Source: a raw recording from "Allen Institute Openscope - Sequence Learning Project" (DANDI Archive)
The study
Head-fixed mice on a running wheel passively watch three 2 s greyscale natural movie clips (A, B, C) while multi-plane two-photon imaging records four visual cortical areas at two depths each. Random-order sessions come before and after training on a fixed A-B-C sequence. It asks whether cortical neurons come to predict a learned sequence, and whether this is common to several areas.

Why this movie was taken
It is one excerpt of many recordings, not chosen for its content, from a random-order session with three earlier training sessions on record, 42 min in. Awake female mouse 687158, 132 days old, Cux2-CreERT2;Camk2a-tTA;Ai93; primary visual cortex, 263 µm deep. GCaMP6f in upper-layer excitatory neurons brightens when a cell fires. Left: fluorescence. Right: dF/F against each pixel's median in this clip, 0% black to +75% white; flickering speckle is noise. 142 frames, 0-59.32 s, about 0.42 s apart, each averaging 4 raw frames; motion-corrected, smoothed; 1.21 µm pixels. Running speed 0 throughout. Onsets (s): A -1.2, 0.8, 6.8, 8.8, 24.9, 36.9, 38.9, 40.9, 42.9, 56.9; B 16.8, 18.8, 32.9, 46.9, 52.9; C 12.8, 14.8, 22.9, 26.9, 28.9, 48.9, 54.9; grey 2.8, 4.8, 10.8, 20.8, 30.9, 34.9, 44.9, 50.9, 58.9.

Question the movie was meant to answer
Which cells change brightness, when, and does this relate to the clip or grey screen shown?

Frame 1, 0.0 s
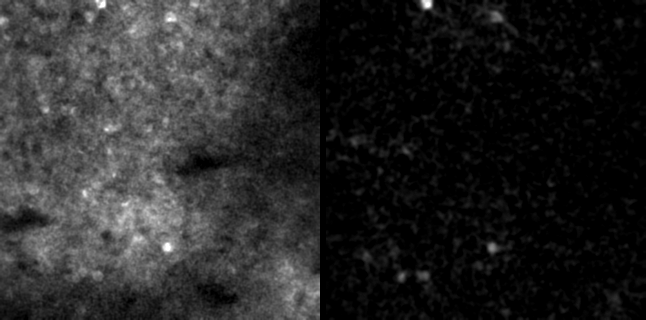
Excitatory neurons in the upper layers of primary visual cortex are firing sparsely here, about 1.2 s into clip A, in a mouse that is awake but standing still. At 263 µm the plane probably lies in deep layer 2/3, perhaps near layer 4, where pyramidal cells combine thalamocortical drive relayed through layer 4 with local recurrent and feedback input, while inhibitory cells, unlabelled here, keep firing sparse. Spikes open voltage-gated calcium channels, and GCaMP6f brightens as it binds the calcium; it decays over several hundred milliseconds, so each signal reports recent firing. The somata sit in a hazy neuropil of labelled dendrites and axons, interrupted by dark, elongated gaps that are probably blood vessels absorbing light and lacking the indicator.

Only a handful of cells stand above their own median: one strongly at the field's edge, a neighbour with a thin process that may be its dendrite, a compact soma between the lower vessels, and a weaker pair nearby. Most of the tissue, including the close-up region, shows little beyond noise. These cells may be answering clip A, but one moment cannot separate that from spontaneous firing; the random-order repeats of A, B, C and grey will test whether each cell's response recurs.

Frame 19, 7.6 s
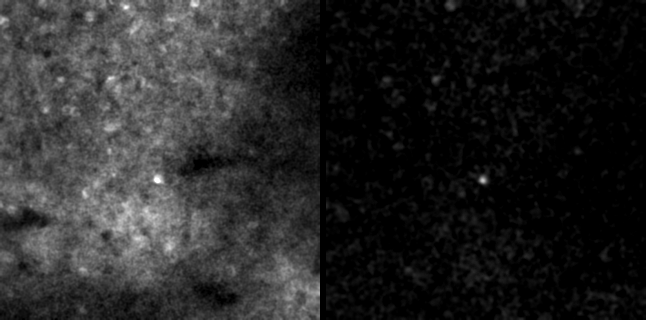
Firing passes from one small set of neurons to another, and much of it occurs without a movie clip. The compact lower soma from the first note fades as A restarts, brightens again 0.5 s into the repeat and is near its median by 2.5 s. The strongest burst of these first seconds belongs to a soma below the central vessel: it starts rising late in A, is very bright 0.1 s into grey and has largely faded 0.4 s later, so grey did not start it. A cell near the lower vessel is then active from 3.8 to 5.0 s. Beside the central vessel, another soma fires moderately at 4.2 s, is faint at 5.0 s and is very bright by 5.9 s, about 0.9 s before A returns. A's onset therefore cannot have caused that burst. Its weaker signal at 7.6 s could be residual calcium or some further spiking.

The diffuse neuropil signal drops by 2.5 s, still within A, and recovers by 6.3 s, still in grey. This probably reflects shared changes in cortical state. At 7.6 s, 0.8 s into A, the lower soma shows no clear response, which weakens, but does not exclude, a clip-A response.

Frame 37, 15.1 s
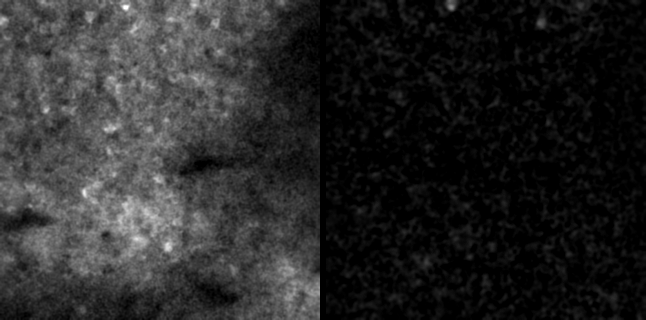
Firing stays sparse and keeps changing hands, with no population-wide response at a clip onset. The soma beside the central vessel fades to a faint signal by 8.8 s and is near its median by 10.1 s, as expected if its burst before A had ended and GCaMP6f was releasing calcium. The second A does not visibly re-excite it at 10.1 s, so it still looks unrelated to A's onset.

Late in that A, a cell at the field's edge is active. In grey, one upper soma signals at 11.4 s, then a close neighbour at 12.6 s, together with a brighter cell just above the lower vessel, the same one that was active in the earlier grey. Two neurons fire in turn during C. A soma left of the central vessel is quiet at 12.6 s, bright from 0.7 to 1.1 s into C, and near its median by 15.1 s. A second soma, toward the left edge, bursts more strongly at 1.5 s and fades within 0.42 s. Such brevity would suit tuning to single moments of C, but spontaneous firing could look the same. The second C, only 0.3 s old, will test this.

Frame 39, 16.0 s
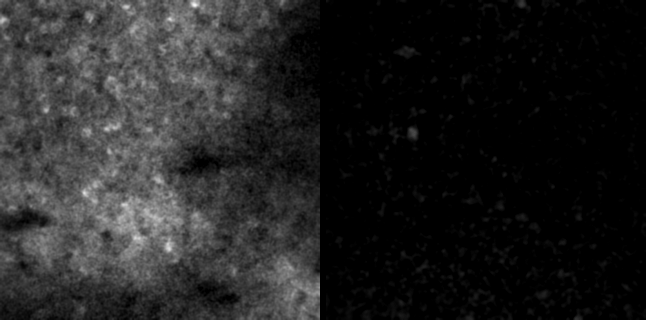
The second C excites only a few neurons and no visible group response, so drive to this plane remains sparse. A soma left of the central vessel is quiet at 15.6 s and modestly bright at 16.0 s, 1.2 s into C. It lies about 75 µm from the cell that fired near this moment of the first C; that earlier cell stays at its median at both 0.8 and 1.2 s. Its response has therefore not recurred so far, which weakens tuning to that moment of C, although one failed repeat cannot exclude it.

The lower soma active during A at the start brightens modestly at 15.6 s and is near its median at 16.0 s, which argues against selectivity for A. An upper cell signals at both times, while two others near the upper edge fade from 15.1 s.

Diffuse neuropil signal also falls, during C. The fine texture of the quiet tissue stays the same, so waning shared input to these dendrites and axons is a likelier cause than movement of the plane.

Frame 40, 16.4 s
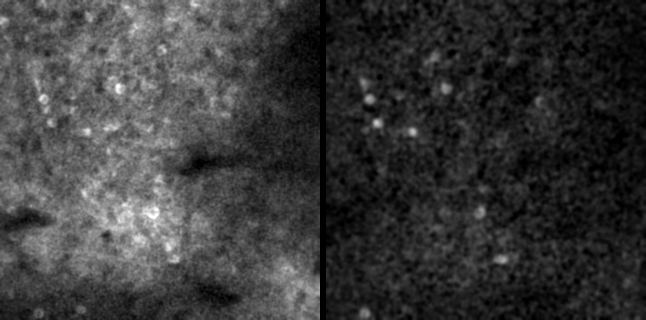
Several neurons brighten together late in the second C, 1.6 s after its onset, and the neuropil rises with them in one 0.42 s step. The diffuse signal gains roughly a tenth across the whole field, yet the fine texture of quiet tissue and the shape of the vessels are unchanged. A real surge of shared input or arousal therefore explains the event better than movement of the tissue in depth.

Individual somata rise well beyond this shared gain. In a cluster at the left, one cell shows a thin process that is probably its dendrite, and its neighbour is the soma that burst 1.5 s into the first C. That neighbour has now fired at almost the same moment of both Cs, which makes it the best C candidate so far, although a surge that recruits many cells weakens the case for private tuning. Two lower cells join, and the soma left of the central vessel, already active at 16.0 s, strengthens. Ring-shaped somata near the lower edge also brighten; their weak dF/F is no sign of silence, because dim tissue is damped there.

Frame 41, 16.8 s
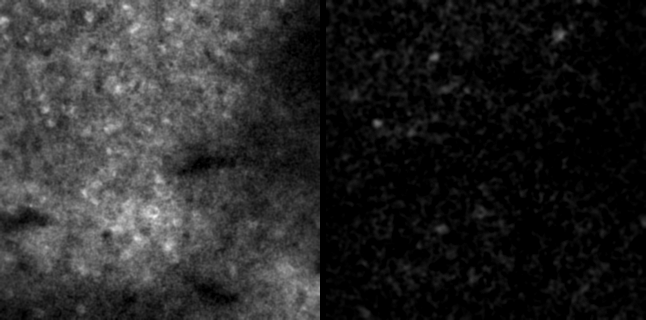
Most of the neurons that stood out late in C lose signal within 0.42 s as the shared surge ends. The left-cluster soma and the cell left of the central vessel fall to roughly half or less of their peaks, about what GCaMP6f decay would give if their spiking stopped with the surge. The diffuse neuropil drops in the same step, while the texture of the quiet tissue and the vessels stay the same, so a brief volley of common input fits better than tissue leaving the plane. The mouse is not running, but a small postural or facial movement could have accompanied such a burst of arousal. B is only just starting, too recently for its onset to have ended the surge.

The left-cluster soma and one near the upper edge still exceed their medians, consistent with residual calcium or a few further spikes. A soma at the upper right brightens as its neighbours fade, probably through new firing.

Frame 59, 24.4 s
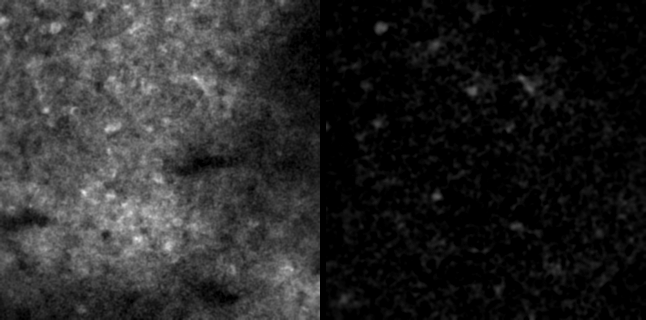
The neurons and their neuropil fall almost silent through the second B and the grey, then a group fires early in the next C. Two left-edge somata signal late in the first B. By 0.6 s into the second B, one upper soma stands out while the neuropil is below its median. After a weak return late in B, the tissue is nearly silent 1.1 s into grey. Because the dip began during a clip, it cannot simply reflect loss of stimulus; a shared drop in input or arousal is plausible.

Just after C starts, diffuse signal rises on one side, perhaps from local input. At 0.7 s about half a dozen cells brighten abruptly: an upper-left soma, one near the left edge, a bright cell by the lower vessel, and a cluster below the central vessel that includes the soma seen bursting at 2.9 s. Most fade by 1.1 s. At 1.5 s weaker signals remain, among them a cell with a thin, probably dendritic process and the left-cluster cell, which also fired 1.5 and 1.6 s into the two previous Cs. It is faint this time, but three Cs in a row make tuning to that moment more plausible.

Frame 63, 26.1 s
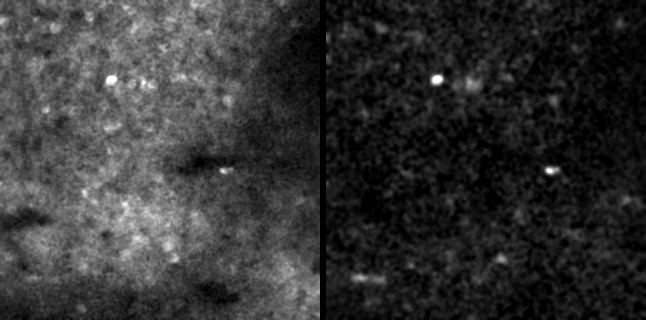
Two neurons fire strongly early in clip A while most of their neighbours stay quiet, so recruitment remains sparse. An upper soma and another beside the far end of the central vessel are faint 0.3 s into A, very bright by 0.8 s and still bright at 1.2 s. This fast, shared rise fits strong bursts outpacing GCaMP6f decay, and its timing fits visual drive from A. The vessel-side soma sits at the opposite end of the vessel, about 80 µm from the one that burst in grey at 5.9 s, so it brings no record of firing without a clip. Still, neither cell stood out at similar latencies in earlier A trials, so spontaneous firing or variable responsiveness remains plausible.

The cell with the thin process had already faded as C ended. By 1.2 s into A, a small group beside the upper soma and the wider neuropil brighten. The central vessel looks altered mainly where the bright soma overlies its end, so this late rise is probably real, through local or shared input recruited after the two cells began to fire.

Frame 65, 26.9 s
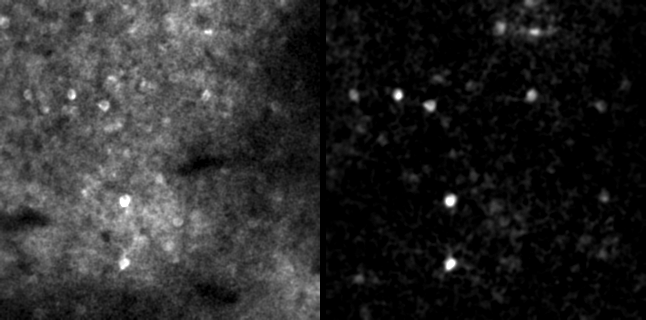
Firing passes to a different small set of neurons late in clip A, as the two early responders go quiet. The upper soma and the one beside the central vessel weaken by 1.6 s into A and are near their medians by 2.0 s, as expected when GCaMP6f releases calcium after brief bursts.

A left soma and one below and left of the central vessel are already active at 1.6 s and strengthen by 2.0 s. A lower soma jumps from faint to very bright, and several upper cells join. C is only just beginning, so it cannot explain the earlier rises and is probably too recent to explain the later ones. This turnover fits different cells preferring different moments of A, but spontaneous firing remains possible. None of these cells fired clearly late in the three earlier A trials, so their link to this moment of the clip is untested.

Diffuse neuropil falls meanwhile. A slight focal shift may contribute, but would not readily explain these strong, isolated somatic rises.

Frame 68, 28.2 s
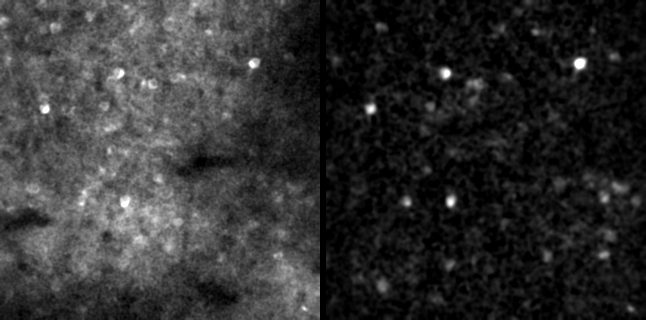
Activity passes through successive small groups of neurons as C plays, again without a population-wide response. A soma below the central vessel, in focus but quiet as C began, is very bright at 0.4 s, much weaker by 0.9 s and near its median by 1.3 s. The same soma fired 0.7 s into the previous C, so it has now answered early in two Cs running; it also burst as A gave way to grey at 2.9 s, so any tuning is not exclusive. The lower soma that fired late in A fades over the same interval, as expected when GCaMP6f releases calcium.

The cell below and left of the vessel, bright since late in A, stays near its peak through 0.9 s and dips only modestly by 1.3 s. Such persistence suggests continued spiking across the change from A to C, so neither clip alone drives it.

By 1.3 s, an upper soma and one at the upper right have lit up abruptly, while a left soma, faint at 0.9 s, has strengthened. Diffuse neuropil signal also rises, perhaps from shared input. Different moments of C may recruit these cells, but one trial cannot exclude spontaneous firing.

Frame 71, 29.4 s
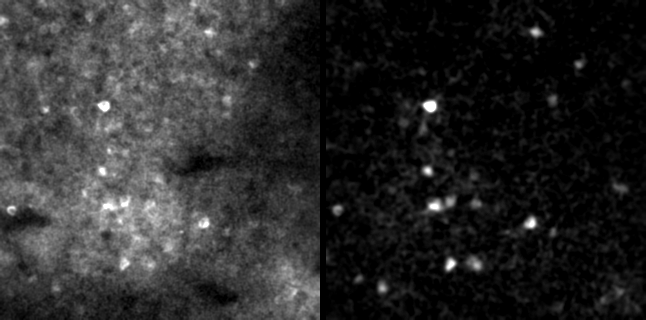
Firing keeps passing between small groups of neurons as the first C ends and the second starts. The upper and left somata that lit up at 1.3 s into C fade sharply by 1.7 s, as after brief bursts, while the upper-right cell stays bright until then and is faint 0.5 s into the second C.

By 0.5 s into this C, a soma below and beyond the central vessel becomes bright, having been faint at 0.1 s. It is a neighbour, about 34 µm from the cell that burst 0.4 s into the previous C; that cell stays near its median now, so its early response has failed on this trial. An upper-left soma does recur: bright from the changeover to 0.9 s of the previous C, it is rising at 0.1 s and very bright by 0.5 s. Its first burst began just as A ended, so visual drive from C is likely only for the second. Several lower cells also strengthen. Diffuse neuropil falls meanwhile, so a general rise in input is unlikely.

A soma left of the vessel lights up 1.7 s into the first C and fades slowly. It is not the cell that fired in the first C of the movie, which stays quiet.

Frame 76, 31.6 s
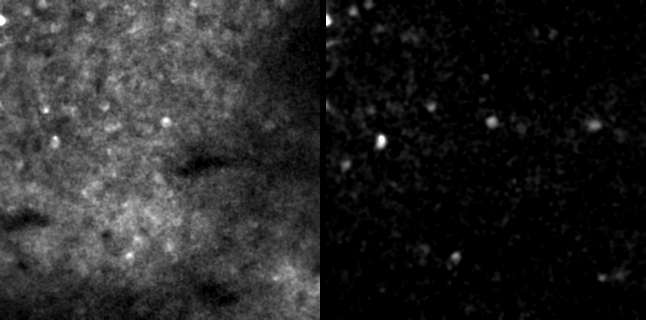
Firing moves to a new upper group of neurons as the second C continues, and new cells then fire after grey replaces it. The lower group and the soma that lit 0.5 s into C fade by 1.0 s, so that burst stays brief. At 1.0 s the left soma beside the bright upper-left cell lights abruptly, with thin, probably dendritic processes faintly visible. It is the same cell that brightened 1.3 s into the previous C, so it has fired near one moment of two consecutive Cs, more strongly this time; this supports tuning to that part of the clip, though two trials are few. It then declines over about 1.5 s, as GCaMP6f would after a strong burst. Its neighbour fades more slowly, suggesting some continued spiking. Several cells near the upper edge peak between 1.0 and 1.8 s.

The upper-right cell that lit 1.3 s into the previous C does not visibly recur at 1.4 s, which weakens its link to that moment of the clip.

In grey, a left soma is bright at 0.2 s and another at 0.7 s, while one above the vessel persists. These could be offset responses or spontaneous firing. The vessel's outline stays fairly stable, so focal movement is an unlikely cause.

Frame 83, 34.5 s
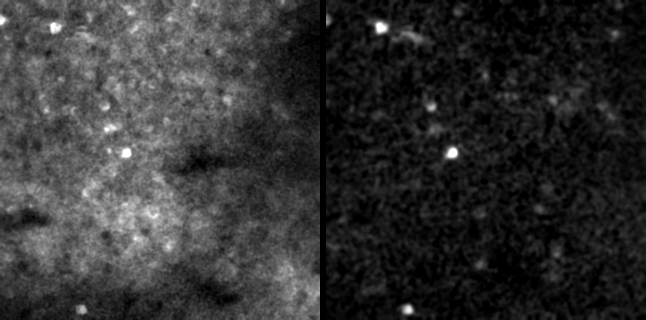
Neurons fire in sequence through the end of grey and into B. In grey, the cells lit after C fade, then an upper-left soma near the corner becomes very bright between 1.1 and 1.5 s and stays so at 1.9 s, with no clip to drive it. It is faint 0.8 s into B and abruptly bright again at 1.6 s, so it is active in both conditions and not selective for B.

The other upper-left soma, which burst early in both preceding Cs, is very bright by 0.3 s into B and decays over the rest of the clip, as GCaMP6f would after a short burst. Firing soon after the onset of two different clips suggests a response to clip onset, or to features they share, rather than to one clip. At 1.2 s a soma left of the central vessel lights up with thin, probably dendritic processes, and it stays bright at 1.6 s, suggesting continued spiking. It also fired late in A and early in C near 27 s, so it is not tied to B. A lower-edge soma also strengthens.

Diffuse neuropil is low late in grey and higher during B while the vessels keep their outline, so shared visual input or arousal probably rose. B's second earlier showing lowered this signal, so the link to B is inconsistent.

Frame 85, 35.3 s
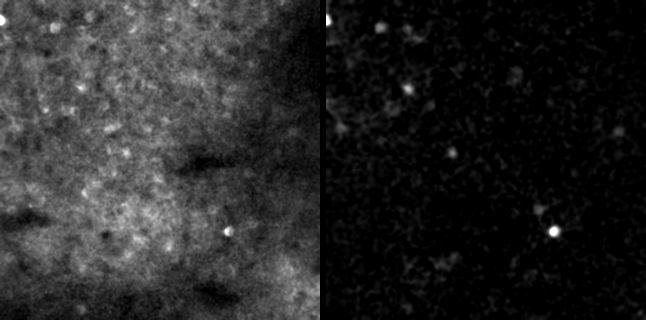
As B gives way to grey, the neurons active late in the clip wind down and a different few take over. The soma left of the central vessel dims over two steps to a faint signal by 0.4 s into grey, and the lower-edge soma is already weak at the changeover. Both fit GCaMP6f releasing calcium after firing that ended with, or just before, B. The upper-left soma stays very bright at the changeover and then drops, so its spiking probably lasted slightly longer.

Between the central and lower vessels, a soma not evident at 1.6 s into B is moderately bright as grey begins and very bright 0.4 s later. Its continuing rise implies further spikes, perhaps an offset response, a late response to B, or spontaneous firing. A left-edge soma and another upper-left cell also strengthen in grey.

Diffuse neuropil signal falls while the vessels largely keep their outline, consistent with less shared input once B ends, though one transition cannot establish this.

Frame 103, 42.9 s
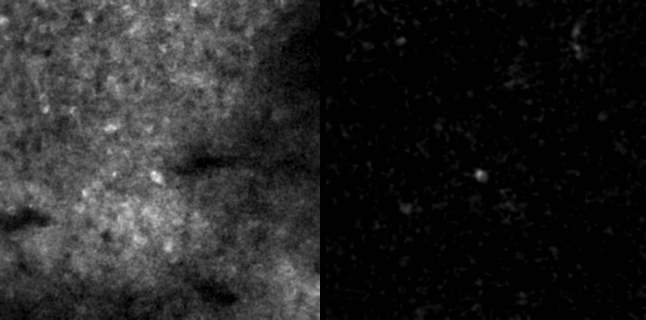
Different small sets of neurons fire as grey gives way to three repeats of A, and one cell may be answering the start of the clip. The soma between the vessels fades in grey, while an upper soma bursts from 0.9 s and several others join before A. The upper cell has a diffuse halo, perhaps its dendrites or local neuropil; this lingers weakly for seconds, too long for GCaMP6f decay after one burst, so activity there probably continued.

Of two lower-left neighbours, one fires 0.2 s into the second A and 0.3 s into the third, fading within a second each time. It was not active that early in the first A, so tuning to A's opening is only tentative. Its partner follows another schedule: it lights late in the first A, stays bright into the second, and fires again 0.8 s into the third. Their signals overlap but do not start together. A soma beside the far end of the central vessel peaks 1.5 s into the second A.

As the third A ends, the soma beside the central vessel that burst in grey at 5.9 s is active again, so it is tied to neither. Neuropil is lower by the later repeats, perhaps through adaptation or reduced arousal.

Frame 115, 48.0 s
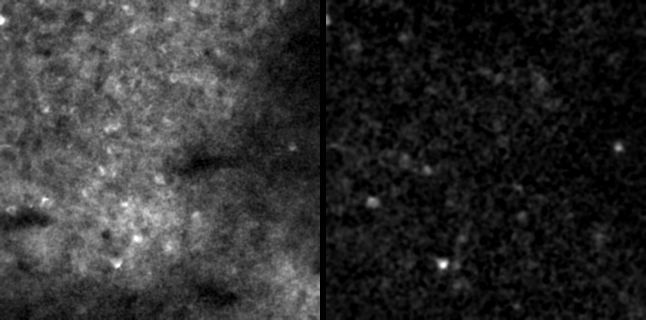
Sparse firing nearly dies out during the fourth A and early grey, then returns before and during B. The soma beside the central vessel fades by 0.9 s into A. Of the two lower-left neighbours, one brightens 0.4 s into this A, its third consecutive response within 0.4 s of A's onset, while its partner stays silent; this supports tuning to A's opening in the first cell and argues against the pair acting as a unit. An upper soma fires briefly 1.7 s into A. As grey begins, a soma below the central vessel bursts very brightly; 0.4 s later it is faint, yet it is the only cell that stands out.

By 1.4 s into grey, a left-edge soma and a few others are active. The left-edge cell peaks 1.8 s into grey, then declines through 0.2 and 0.6 s of B, as GCaMP6f would after a burst; B did not start it.

By 1.1 s into B that cell is quiet, a neighbour is active, and a lower soma that lit at 0.6 s is very bright. It lies about 70 µm from the lower-edge cell of the previous B, so no response has recurred there. Diffuse neuropil is also higher, as in that B, suggesting shared visual input or arousal.

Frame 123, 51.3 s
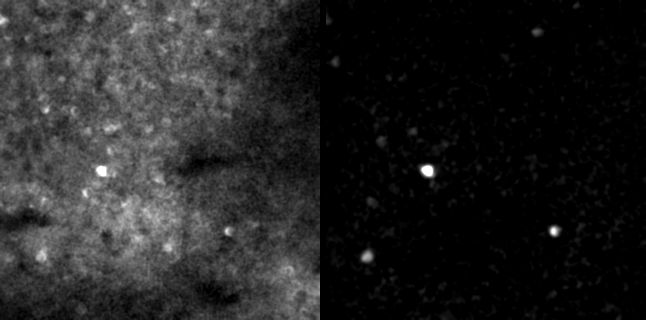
A broad group of neurons is recruited late in B and early in C, and one of them, left of the central vessel, then sustains strong activity into grey. From 1.5 s into B to 0.7 s into C, around ten cells are bright at once. The sustained cell is faint 1.1 s into B, bright by 1.5 s and still very bright 0.4 s into grey. GCaMP6f decay from one burst could not last about 3 s, so it probably kept spiking, perhaps through recurrent input or raised excitability. It is not the cell that lit 1.2 s into the earlier B, but the one that fired from 1.7 s into C at 28.6 s; here C did not start it.

The lower soma fades within 0.4 s. The soma between the vessels, which fired after B at 35.3 s, is bright 0.3 s into C and persists into grey, so it is not simply an offset responder. The upper-left soma that burst early in the earlier Cs and B peaks again 0.7 s into C and is nearly silent when C ends, its fourth early-clip burst.

A lower-left soma strengthens in grey while diffuse neuropil falls. The vessels largely keep their outline, so shared input or arousal probably dropped, but the neuropil had already dipped during C.

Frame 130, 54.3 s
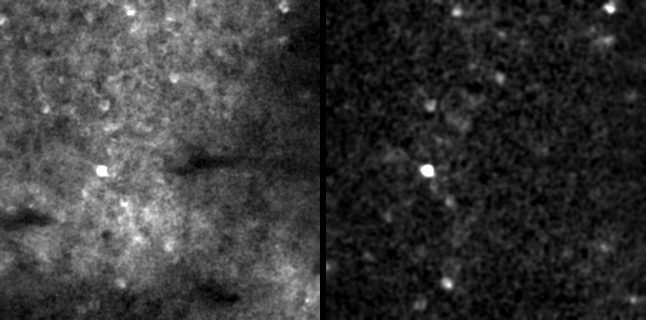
The neuron left of the central vessel keeps up strong activity through grey and into a new B, now for about 6 s, so no single clip can be driving it. It probably continues to spike, though its signal exceeds the +75% ceiling, which could hide a slow decline.

In grey, the lower-left soma weakens, then bursts 1.3 s in with a thin, probably dendritic process. It is still very bright 0.1 s into B and fades by 1.0 s, so B did not start it. The soma between the vessels also persists late into grey, so its firing outlasts C.

Within B, the upper-left soma is very bright by 0.5 s and declines by 1.4 s. It did the same in the B at 33 s and early in three Cs, but stayed silent in the B between, so early-clip drive is likely yet unreliable. A lower-edge soma is bright at 1.4 s. It is a different cell from those that lit low in the field in the previous two Bs, so no mid-B response has recurred. Diffuse neuropil rises by 1.0 s, as in the last two Bs, supporting shared visual input.

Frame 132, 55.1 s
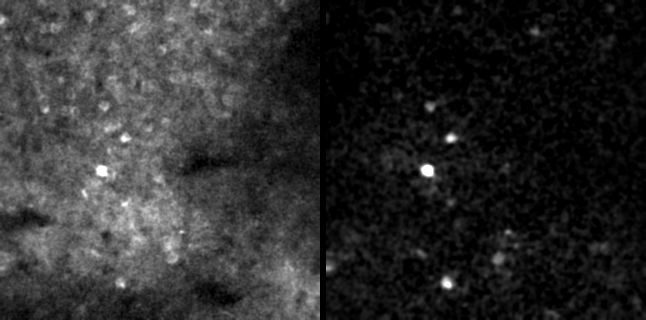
Neurons are still firing sparsely, with quick turnover, as B gives way to C. The lower-edge soma and an upper-left soma dim together 1.8 s into B and are brighter again within 0.42 s, while a soma below the persistently active cell does the opposite, showing its clearest ring at that moment. The texture of the quiet tissue does not change, so separate bursts with GCaMP6f decay between them explain this better than the tissue shifting in depth. The soma below the persistent cell is the one that fired across late A and C near 27 s, so it has now been active in all three clips.

The lower-edge soma is very bright 0.2 s into C, so its activity is not confined to mid-B; it also brightened 0.3 s into the previous C. The cell left of the central vessel remains saturated, now for nearly 7 s, consistent with continued spiking.

Another soma just above it lights abruptly as C begins, probably by firing, though 0.2 s is too soon to credit C confidently. Diffuse neuropil falls, probably through reduced shared input.

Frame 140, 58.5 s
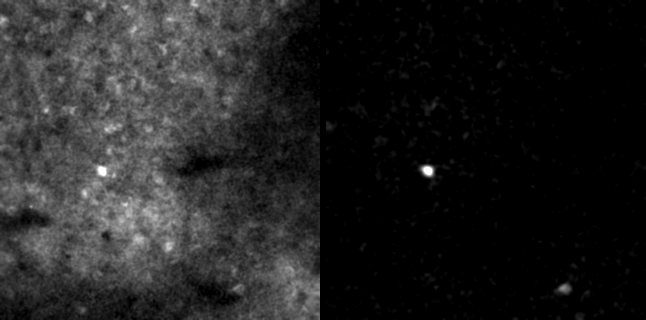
The neuron left of the central vessel falters for the first time in about 10 s, as nearly all its neighbours fall quiet during A. It stays saturated through C and 0.3 s into A, dims by 1.2 s, then is very bright again at 1.6 s. Its spiking probably paused or slowed, letting GCaMP6f release calcium, before a new burst. Spanning every clip and grey, its activity reflects an active state of the cell more than any one stimulus.

Before this, small groups keep taking turns. A soma below the central vessel is moderately bright 0.6 s into C; it belonged to the cluster that fired 0.7 s into C at 23.6 s and has been near its median otherwise, a tentative recurrence after three silent Cs. The strongest new burst comes from the soma between the vessels, very bright 1.1 s into C. Other cells are active at 1.5 s, and a left soma at 1.9 s. Two more nearby light 0.3 s into A and are nearly gone by 1.2 s.

Diffuse neuropil signal also falls to its median or below while the vessels largely keep their outline, so shared input or arousal probably dropped. Only a soma beside the lower vessel newly strengthens at 1.6 s; the earlier late-A group does not recur.

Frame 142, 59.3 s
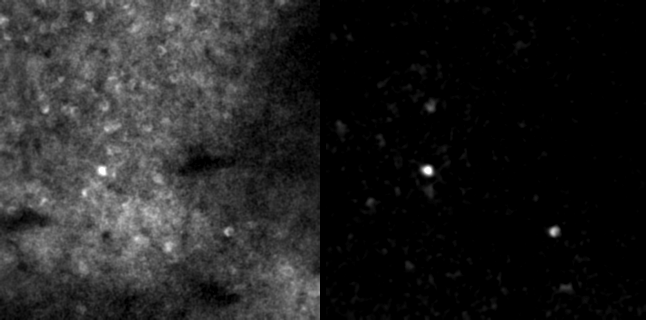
Neurons fire sparsely as A gives way to grey, with one cell brightening only after the clip ends. The soma between the central and lower vessels is not evident at the changeover but bright 0.4 s into grey, its cytoplasm forming a ring around the dimmer nucleus. It is the cell that rose after B at 35.3 s, so it has now twice fired just after a clip. But it also fired through C and grey from 49 to 53 s and 1.1 s into C at 56.0 s, so it is an often-active cell rather than a clear offset responder.

The upper-left soma that burst early in several Bs and Cs lights just as A ends and is faint 0.4 s later, as after a brief burst; its rise is too early to credit to grey and shows that it can fire outside those clips. A weaker left soma and the one beside the lower vessel also fade. The neuron left of the central vessel stays saturated through the change, so its renewed spiking probably continues regardless of the stimulus. Diffuse neuropil remains near its median, giving no sign of a shared offset response. In this excerpt, tuning to clips or grey remains suggestive for a few cells and unproven.

